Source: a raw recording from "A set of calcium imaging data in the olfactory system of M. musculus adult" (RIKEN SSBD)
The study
In vivo two-photon GCaMP imaging of the adult mouse olfactory system, from sensory neurons to mitral/tufted cells, comparing activity during nasal airflow and during odors at several dilutions.

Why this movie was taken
It is one trial of a concentration series that also includes blank trials and mixtures labelled acetophenone or guaiacol. The mouse is living and tracheotomized, with artificial sniffing (one cycle per 0.6 s, inferred). GCaMP3 (brighter when calcium rises) is in olfactory bulb mitral/tufted cells, inferred to be dendrites in glomeruli. The odor is a mixture containing acetophenone, 1:100, read from the file label; the proportions are unknown. Both panels show the same 509 x 24 µm strip. Top, gray: fluorescence. Bottom: dF/F against the mean of 48-53 s (black no change, red +30%, yellow +80%, white +150% or more, blue -25%, cyan -50%), blurred, detector offset not subtracted. The 207 frames, each the mean of 3 scans, are 0.106 s apart, from 48.0 to 69.8 s of a 73 s recording. Stimulus times are not recorded; onset at about 55 s is inferred from other trials. Motion and bleaching are not corrected.

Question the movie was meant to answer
Does fluorescence along the strip change around the inferred odor time, and if so where, in which direction and for how long?

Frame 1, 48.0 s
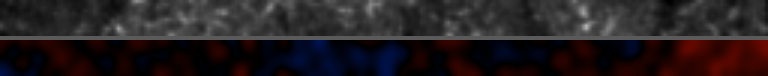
The strip probably crosses several glomeruli of a living mouse's olfactory bulb, where mitral and tufted cells spread their apical dendritic tufts. Each glomerulus, known from other work to be typically under 100 µm wide with a median effective diameter near 78 µm [PMC12686850], collects axons from sensory neurons sharing one odorant receptor. Those axons release glutamate onto the tufts, and the resulting depolarization and spikes admit calcium, which brightens GCaMP3. Periglomerular and short-axon cells inhibit the same circuit, so an odor can raise calcium in some glomeruli and lower it in others. Because the mouse is tracheotomized, artificial sniffing sets nasal airflow, and airflow alone can drive sensory neurons mechanically. The trial asks how the acetophenone-containing mixture alters this ongoing activity.

The tissue is now in its pre-odor state, about 7 s before the inferred onset. Resting GCaMP3 fluorescence is patchy, with brighter stretches of probable dendritic neuropil separated by dimmer gaps that may be glomerular borders. Calcium is close to its baseline mean but not uniform: one end of the strip is about 8% above it, while a central stretch sits about 4% below. The raised end could reflect spontaneous or sniff-driven mitral/tufted activity, but tissue motion could also cause it, and the smaller speckles are within likely noise. One frame cannot show whether it follows the 0.6 s sniff cycle.

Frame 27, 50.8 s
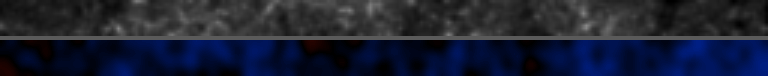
The mitral/tufted dendrites are probably answering each artificial sniff: calcium rises and falls about every 0.6 s in almost every stretch, with four to five cycles since 48.0 s. The swings are modest, roughly 8-10% either side of the mean in the central stretches and at the end that was raised at 48.0 s, and smaller elsewhere, least regular at the opposite, dimmer end. The present strip-wide low is the trough of one cycle rather than a separate state.

The stretches do not peak together. The end that was raised first leads its neighbours by about 0.1 s, and a central stretch trails them by about 0.05 s, so at 49.8 s that end was already high while the centre had barely left its trough. The timing steps fall at dim gaps between neuropil patches, which suggests that each glomerulus is driven at its own moment of the sniff. In other work, sensory axons in most glomeruli lock to the sniff cycle [PMC7378796]. Tissue moving through focus with each sniff could add to the pulses, because the dim gaps brighten slightly too, but the dendrites do not shift sideways. These swings set the level an odor response must exceed.

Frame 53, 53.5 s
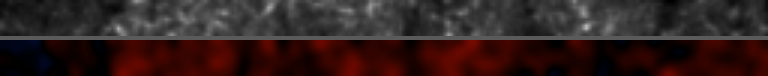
The mitral/tufted dendrites are still cycling with the sniff, and the current rise is another airflow-sized wave rather than an odor response. Calcium has peaked about every 0.6 s since the strip-wide low at 50.8 s, near 51.1, 51.7, 52.3, 52.9 and now 53.5 s through the central neuropil, each time by roughly 6-12% above the mean with troughs 6-11% below it. The present wave, about 7-9% in the centre, is no larger than those before it.

The end that leads the cycle was high on its own at 52.1 s while the centre was in its trough, and its rise stopped sharply at a dim gap, as expected if a separate glomerulus follows its own sniff phase. The opposite end and the stretch next to the leading end swing only about 4-5%, so their sensory neurons are probably less sensitive to airflow, or their indicator is dimmer. Because the order of the stretches repeats from sniff to sniff, the rhythm probably reflects neural drive set by airflow. Bright structures keep their positions, arguing against large sideways motion; axial motion remains possible.

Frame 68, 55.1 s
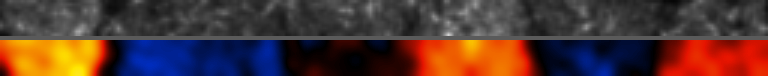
The odor has probably reached the sensory neurons: within one 0.1 s step before 55.1 s, mitral/tufted dendrites in three separate stretches fill with calcium. One end, dim and only weakly modulated before, rises about 65%, a patch beyond the centre about 50%, and the opposite end about 30%, all well above the earlier sniff swings of roughly 10%. The complete patch is about 80 µm wide, and the rises stop sharply at its edges, as expected if each glomerulus receives axons carrying one receptor type and only some receptors bind the mixture. Structures between them stay in place, so motion is an unlikely cause. In a blank trial of this series, the same moment brought rises of up to about 20%, so a change of airflow at valve switching may add to the onset, but is too small to account for it.

The intervening dendrites are 5-11% below baseline. This could be early inhibition through periglomerular or short-axon cells, but their troughs at 53.8 and 54.35 s were about as deep and the next was due near 55.0 s, so it may be only the sniff trough.

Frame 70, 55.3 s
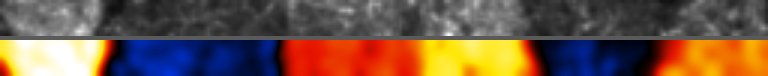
The odor response is spreading to another glomerulus while the first ones strengthen. At 55.1 s the dendrites of a central stretch about 90 µm wide were near baseline; one frame later they were up about 25%, and they now reach about 35%. They meet the earlier-responding neighbour at a sharp border, so calcium did not sweep gradually across. This glomerulus probably receives a later or weaker sensory input, perhaps from receptors with lower affinity for the mixture, although its ordinary airflow-driven rise may contribute.

The three early stretches are still climbing, to about 140% at the first end, 85-90% beside the centre and 55% at the opposite end, consistent with continuing sensory drive and GCaMP3's slow kinetics.

The two silent stretches remain 6-11% below baseline. By the 0.6 s rhythm their next rise was due now, so a simple sniff trough is less likely than I suggested. In a blank trial of this series, the one beyond the responding patch brightened by nearly 20% at this moment, so its dip here makes inhibition, by periglomerular or short-axon cells or at the receptors themselves, more plausible; shifted sniff timing remains possible.

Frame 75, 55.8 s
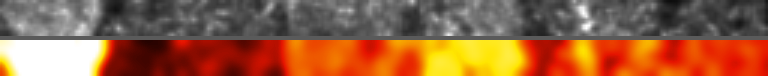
The two stretches that had stayed silent now join in: their mitral/tufted dendrites remain below baseline until 55.6 s, then switch upward together within about 0.2 s. The one beside the first responder reaches only 10-20%; the other reaches about 30-50%, and a small bright structure inside it, perhaps a thick dendrite or a cell body, rises further. Their simultaneous start despite their separation points to a shared drive, probably the sniff due near 55.9 s. Having apparently missed the 55.3 s rise, they may have been briefly inhibited and then released, but delayed odor input or rebound excitation is also possible.

Two early responders have already passed their peak. The opposite end topped out near 65% at 55.5 s and has fallen to 35-40%, and the patch beyond the centre reached about 97% at the same time and has eased to 80-85%, so their odor drive is probably brief or sniff-modulated. The first end stays above 150%, and the central glomerulus, after a brief dip, reached almost 50% and holds near 45%. Continuing sensory input, smoothed by slow GCaMP3 decay, probably sustains those two. Glomerular borders stay in place, so sideways motion is unlikely.

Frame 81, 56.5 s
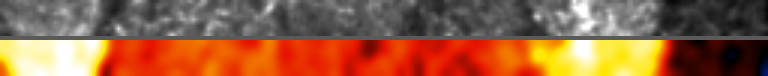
The odor response is being redistributed among glomeruli: the late-joining pair now surges while two early responders lose their calcium. In the stretch beside the first responder, mitral/tufted dendrites sank back to baseline by 56.1 s, then climbed to about 40% between 56.3 and 56.5 s. Its distant partner rose at the same moment, to about 100%, with its bright structure higher still. This comes roughly 0.6-0.7 s after their first joint rise, supporting a shared sniff-locked drive, now stronger. Building odor input or weakening inhibition could explain the growth.

The patch beyond the centre keeps emptying, from about 75% at 56.0 s to 30-35%, and the opposite end is back near baseline. Their sensory drive has probably weakened, through adaptation or presynaptic inhibition; inhibition recruited by the surging stretch between them, or sniff phase, could contribute. The central glomerulus pulses between about 27% and 45%, peaking near 56.25 s, about 0.2 s before its neighbour in the pair. The first end is easing, to about 135%.

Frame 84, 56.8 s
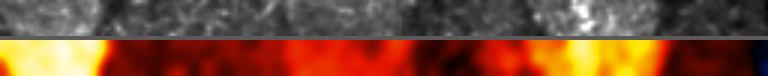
Between sniffs, the odor response is probably ebbing, and the late-joining pair shows this most clearly. Mitral/tufted dendrites beside the first responder lose calcium steadily, from about 40% to 15% in 0.3 s, and their distant partner, after peaking near 108% at 56.6 s, eases to about 75%. This shared fall fits a common sniff-locked drive, with the partner receiving stronger input.

The patch beyond the centre empties unevenly: dendrites nearer the centre return almost to baseline, while those next to the surging partner stay near 30%. It may therefore contain two glomeruli or differently driven dendrites; light scattered from the bright partner could also add to its near side. The central glomerulus sinks to about 20% by 56.7 s, then rises as a unit to about 30% while its neighbours dim. Its previous peak was about 0.6 s ago, so it probably keeps its own, earlier sniff phase.

The first end has fallen to about 120% from more than 150% at 56.0 s. It is losing calcium more slowly than the patch, as expected if its sensory input weakens gradually rather than stopping.

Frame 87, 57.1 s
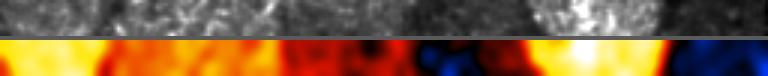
The late-joining pair fires its third and strongest burst, so its mitral/tufted dendrites are probably receiving sniff-locked drive that is still building. Beside the first responder, calcium climbs from about 15% to 55% in 0.3 s, mostly by 57.0 s, and fine dendrites brighten in place. The distant partner starts slightly later, reaching roughly 90-120%. Successive surges near 55.8, 56.5 and 57.1 s match the 0.6 s cycle, now with three growing peaks. Accumulating odor, weakening inhibition or incomplete calcium clearance could each contribute.

As the partner surges, its flanks empty: the opposite end and the centre-side part of the neighbouring patch sink about 5-7% below baseline. Lateral inhibition is plausible, although dendrites touching the partner stay near 10-15%, and a sniff trough or lost airflow drive could also explain it.

The central glomerulus peaked at about 37% near 56.9 s and has fallen to about 20%, out of phase with the pair. The first end declines to about 100%, so its drive is probably weakening.

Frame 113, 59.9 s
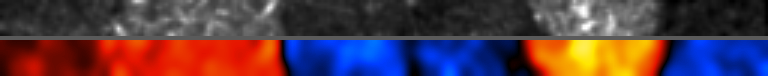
The odor response has narrowed to the late-joining pair, now driven sniff by sniff, while the other glomeruli lose calcium. Beside the first responder, mitral/tufted dendrites complete a burst about every 0.6 s, with peaks growing from 55% to nearly 70% by 58.3 s and then holding, and troughs of about 25-35%. Their partner peaks at 93-107% and falls to 50-65% between bursts, trailing by about 0.1 s. Both therefore probably receive the same rhythmic odor drive, arriving at slightly different sniff phases, while calcium that does not clear between sniffs keeps them above baseline.

The first end declines from about 100% to 15%, but carries sniff-sized ripples on the way down. Its sensory input is probably still arriving at each sniff and shrinking, consistent with receptor adaptation or growing presynaptic inhibition.

The central glomerulus reverses, from 20% above baseline through zero near 58 s to about 22% below, and its sniff pulses fade. The adjoining patch and the opposite end settle at roughly -14% and -18% with pulses of barely 1%. Lasting over two seconds, these lows outlive a sniff trough, which I had kept open. Lateral inhibition through short-axon or periglomerular cells is plausible, as is lost airflow drive. Because the pair still pulses, sniffing continues, and the vanished pulses elsewhere argue that the pre-odor rhythm was neural rather than tissue motion.

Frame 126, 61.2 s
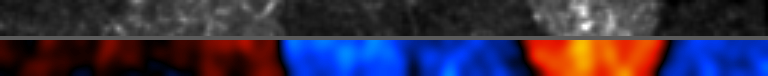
The late-joining pair is still driven sniff by sniff, but its odor input is probably starting to fail. Beside the first responder, calcium in the mitral/tufted dendrites peaks at about 66-68% at 60.1 and 60.7 s, with a trough near 35% between, then collapses to 5-10% by 61.2 s. Their partner peaks around 60.3 s and again at 60.9 s, near 100%, then falls to about 45%. Both keep the 0.6 s cycle, the partner still lagging by 0.1-0.2 s. The final trough is deeper than the previous one in both, as expected if odor is ending or adaptation is advancing, but one sniff cannot decide.

The suppressed glomeruli stay below baseline, the central one at -22 to -28% and the adjoining patch and opposite end at -15 to -19%, and barely follow the pair's surges, although their airflow-driven swings were conspicuous before the odor. This favors sustained inhibition or lost airflow drive over inhibition delivered afresh each sniff. The first end has almost returned to baseline.

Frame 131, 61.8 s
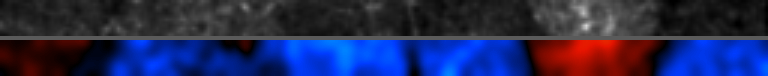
The odor drive to the late-joining pair has probably collapsed. By the roughly 0.6 s rhythm, the mitral/tufted dendrites beside the first responder were due another surge near 61.3 s. Instead they kept losing calcium, crossing baseline between 61.3 and 61.4 s and reaching about 10-15% below it by 61.8 s. Their partner was due near 61.5 s and showed only a small uptick of about 6% at 61.4 s, probably a residual sniff response, then dropped from about 45% to 20%, including its bright structures. This failed surge in both strengthens the case that odor is ending, although receptor adaptation or presynaptic inhibition remains possible. In a blank trial of this series the mean signal also steps down near 61 s, as expected if the stimulus valve closes about then.

The suppressed glomeruli do not recover as the pair quiets, staying at about -20 to -27%. Lateral inhibition maintained by the pair's firing therefore looks less likely, unless that inhibition outlasts the firing; lost airflow drive or slow inhibition fits better. The first end is within 5% of baseline. Borders remain fixed, arguing against sideways motion.

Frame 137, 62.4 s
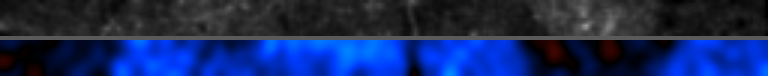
The last odor-excited glomerulus is now returning to its resting level. In the late-joining partner, mitral/tufted dendrites lose calcium from about 20% to baseline in 0.6 s, with the steepest drop in the first 0.1-0.2 s. A sniff-locked surge was due near 62.1 s, and the dendrites show an uptick of only about 3% then. Arriving on the beat, it may be a residual sniff response rather than flicker, but it is about a thirtieth of the odor bursts. This second failed surge strengthens the case that odor drive has ended, with the remaining fall probably calcium clearance and GCaMP3 decay, although adaptation or presynaptic inhibition could still look the same.

The first end settles just below baseline. The stretch beside the first responder, active until 61 s, now stays at about -20%, joining the other suppressed glomeruli at -20 to -27%. None shows its pre-odor airflow swings, so lost airflow drive or slow inhibition remains likeliest. Bleaching can contribute little, because the same stretches in a blank trial of this series drift down by only about 6% at most.

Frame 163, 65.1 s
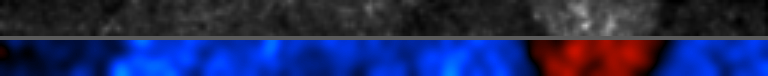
The late-joining partner is being driven by single sniffs again, so its quiet was brief. Its mitral/tufted dendrites rise from baseline to about 12% at 62.7 s, then peak at 63.2, 63.9, 64.5 and 65.0 s, falling almost to baseline each time; the peaks grow from about 8% to 16-18%. This is a clear 0.6 s rhythm and already larger than the partner's pre-odor swings of about 4-5% either side of the mean. Airflow drive may be returning in enhanced form as odor clears, or lingering odor may act on recovering sensory neurons; a single rebound should not repeat.

The central glomerulus is also regaining sniff pulses while still suppressed: it eases from about -27% to -18% at 64.5 s and to -16% at 65.1 s, slightly behind the partner. Its low mean with returning pulses suggests drive that is weakened rather than absent. The stretch beside the first responder, the adjoining patch and the opposite end stay about 20-23% below baseline without clear pulses, and the first end slips to about -7%, so slow inhibition or lost airflow drive persists there. A thin process beside the central glomerulus fades slightly, which a small focus shift could explain, but neither that nor bleaching would produce sharply bordered, rhythmic rises.

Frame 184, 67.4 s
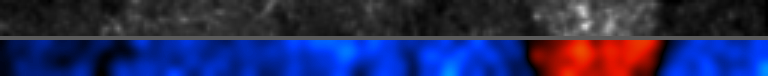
The late-joining partner keeps answering each sniff, and more strongly. Its mitral/tufted dendrites peak near 65.7, 66.2, 66.8 and now 67.4 s, with calcium about 17% above baseline in the first two bursts and 27-29% in the last two, and return to 2-7% in between. The whole glomerulus moves together while its bright dendrites stay in place, so sideways motion is unlikely. Growth favors returning or enhanced airflow drive as inhibition fades, but lingering odor could also give growing bursts if the sensory neurons recover from adaptation faster than the odor clears.

Two suppressed glomeruli follow the rhythm in miniature. The central glomerulus eases from about -25% to -15% once per sniff. The stretch beside the first responder, silent until 66 s, now eases at 66.1, 66.6 and 67.3 s, each time closer to baseline, from -19% to -14%, and slightly ahead of the partner. The adjoining patch and the opposite end remain near -22% without pulses. Airflow still reaches the epithelium, so a general loss of airflow cannot explain their silence; glomerulus-specific adaptation or slow inhibition fits better.

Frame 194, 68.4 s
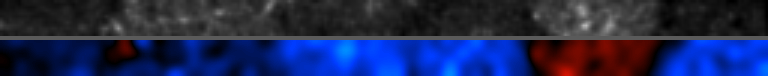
Single sniffs drive the late-joining partner, and the weaker sniff-linked activity in two suppressed glomeruli continues to recover. In the partner, mitral/tufted dendrites lose calcium from about 27% to 9% by 67.8 s, recover to about 23% at 68.0 s, then fall to about 7-11%. The two highs are 0.6 s apart, though this peak is smaller, so the growth at 67.4 s did not continue.

The stretch beside the first responder eases from about -19% to -11% at 67.9 s and to -7% at 68.4 s, while a small structure at its border rises slightly above baseline. The central glomerulus does the opposite, dipping then and easing to -15% at 67.6 and 68.1 s. The two are therefore almost half a cycle apart, whereas before the odor they peaked within 0.1 s of each other; the odor has probably shifted the sniff phase at which one or both are driven.

Their low means suggest slow inhibition or adaptation persists, with little room for bleaching, since the same stretches barely drift in a blank trial of this series. The adjoining patch and opposite end stay near -22%.

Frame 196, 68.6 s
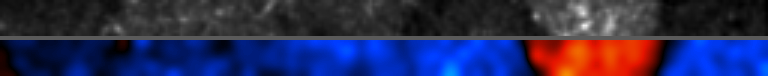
The late-joining partner receives another sniff-driven burst, the strongest since its odor response faded. Calcium in its mitral/tufted dendrites climbs from about 11% to 24% in 0.1 s, then to roughly 35% by 68.6 s, higher along the bright dendrites. The whole glomerulus rises together and stops at its usual borders, with bright dendrites intensifying in place, as expected from synchronous input by one receptor's axons rather than from motion.

Following highs at 67.4 and 68.0 s, this rise fits the 0.6 s cycle. It far exceeds the partner's pre-odor swings of about 4-5% either side of the mean, and a blank trial of this series shows no such growth. The odor has therefore left this glomerulus more responsive to each sniff, either through enhanced airflow drive as inhibition wanes or through lingering odor.

The suppressed glomeruli do not share the burst's size or timing. The stretch beside the first responder has passed its own small peak and returns to about -10%. The central glomerulus eases from -25% to about -19%, at the point in the cycle where it has eased before. The adjoining patch and opposite end do not move, so their suppression remains glomerulus-specific.

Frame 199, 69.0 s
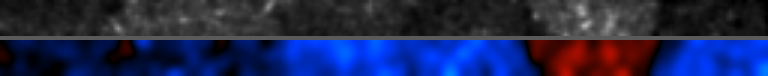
The late-joining partner is clearing calcium after its burst, so the drive behind it was probably one brief volley of sensory input. Its mitral/tufted dendrites fall from about 35% to 13% in 0.3 s. The bright dendrites stay above the surrounding neuropil, perhaps because they were driven harder or clear calcium more slowly. Lingering odor need not be excluded, but it would have to arrive in sniff-sized pulses.

The stretch beside the first responder eases as a unit in the last frame, from about -14% to -6%, and its border structure brightens again. With similar highs near 67.9 and 68.5 s, this fits the sniff cycle and leads the partner by about 0.15 s, much as it did during odor; before the odor the two rose together. The central glomerulus sinks to about -23% as its neighbour eases, meeting it at a sharp border, which supports different sniff phases over uniform bleaching. The adjoining patch and the opposite end stay suppressed.

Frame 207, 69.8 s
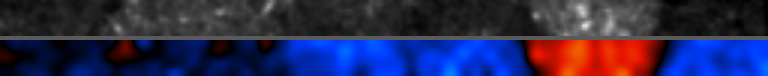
Sniff-by-sniff drive now probably paces three glomeruli, each at its own phase. In the late-joining partner, mitral/tufted dendrites climb from about 13% to 30% by 69.2 s, fall to 13% at 69.6 s, then surge to roughly 32% by 69.8 s. With the 68.6 s peak, this makes three similar bursts about 0.6 s apart. They are not shrinking, which fits restored and enhanced airflow drive; lingering odor remains possible if the sensory neurons are recovering from adaptation as it clears.

The stretch beside the first responder reaches baseline at 69.1 s and again at about 69.6-69.7 s, leading the partner by about 0.1-0.2 s, so its mean has nearly recovered. The central glomerulus does the reverse, deepest at those moments and easing from about -25% to -17% at 69.3-69.4 s. Its low mean with preserved pulses suggests weakened, not absent, drive, through adaptation or slow inhibition. The adjoining patch and opposite end stay near -22% without clear pulses, so suppression there outlasts the recording shown.

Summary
Sensory axons sharing one receptor excite mitral/tufted dendrites within a glomerulus, while local interneurons can restrain them; GCaMP3 reports the resulting calcium. Before odor, the dendrites pulsed every 0.6 s, by about 4-10% either side of the mean, probably driven by artificial sniffs and peaking within 0.15 s of each other. From 55.1 s, calcium rose in sharply bordered stretches, probably glomeruli: first at one end, in the patch beyond the centre and at the opposite end, then in the centre. Two separated stretches dipped, then joined at about 55.7 s and burst once per sniff, growing over the first sniffs and continuing until about 61 s. The patch and opposite end emptied by 57.2 s and the centre by about 58 s, all three settling roughly 20-25% below baseline. The first end declined from above 150% to baseline by 62 s, rippling with the sniffs. When the pair collapsed, the stretch beside the first responder also fell to about -22%. The distant partner resumed sniff pulses from 62.7 s, reaching 30-35% at 68.6-69.8 s; small pulses returned in the centre from about 64.5 s and beside the first responder from 66 s. Adaptation, slow inhibition and altered airflow drive could explain the suppression.

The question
Yes: fluorescence changes, in a different pattern in each stretch. The first end rises above 150% (55.6 s) and lasts about 7 s. The late pair stays raised for about 5.5-6.5 s, with burst peaks near 70% beside the first responder and 110% in the partner. The patch (97% at 55.5 s) and opposite end (65%) rise for about 2 s and the centre (49%) for about 3 s; all three then stay below baseline to the end (69.8 s). A blank trial of the series shows only 15-25% rises near 55.2-56 s, keeps its sniff pulses throughout and drifts down by about 6% at most, so airflow switching and bleaching cannot account for the large rises or the 20-25% lows. It also steps down slightly near 61 s, supporting a stimulus of about 6 s. The movie answers where, in which direction and for how long fairly well, but not why: stimulus times are unrecorded, and the uncorrected offset makes percentages approximate and probably too small in dim stretches.

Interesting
1. Excitation turns into suppression in three stretches, lasting beyond 12 s in two of them, whose sniff pulses vanish although other glomeruli still pulse. The reversal is clear; its cause is uncertain. Adaptation of sensory neurons is known to reduce glomerular responses after longer odor exposure [PMC4585128]. In a guaiacol 1:8100 trial, however, the patch fell to about -34% after a rise no larger than the blank's, so strong prior excitation is not required, at least with that odor. Imaging sensory axons and blocking GABA receptors would separate input loss from inhibition.

2. Two separated stretches start about 0.6 s late and surge more strongly over three sniffs. At 1:300 the same pair starts later (passing 20% about 0.2 s later in the partner and 1.4 s later beside the first responder) and peaks at about half the size, as expected if their receptors need accumulating odor. Early inhibition may add to the delay, since the partner is below baseline at 55.3 s, when in the blank it rises nearly 20%. I am fairly sure of the delay, less of the mechanism. Repeats of each concentration with the odor valve recorded would test it.

3. After the odor, the partner's sniff pulses are more than twice their pre-odor size, and the timing among glomeruli has changed: the centre and the stretch beside the first responder, within 0.1 s of each other before, end almost half a cycle apart, and the partner lags by about 0.16 s. In the blank, pulse size and timing in these stretches hardly change. Enhanced airflow drive, waning inhibition or lingering odor acting on recovering neurons could explain it. Recording sniff pressure, and flushing the nose with clean air or stopping airflow after odor, would help separate them.

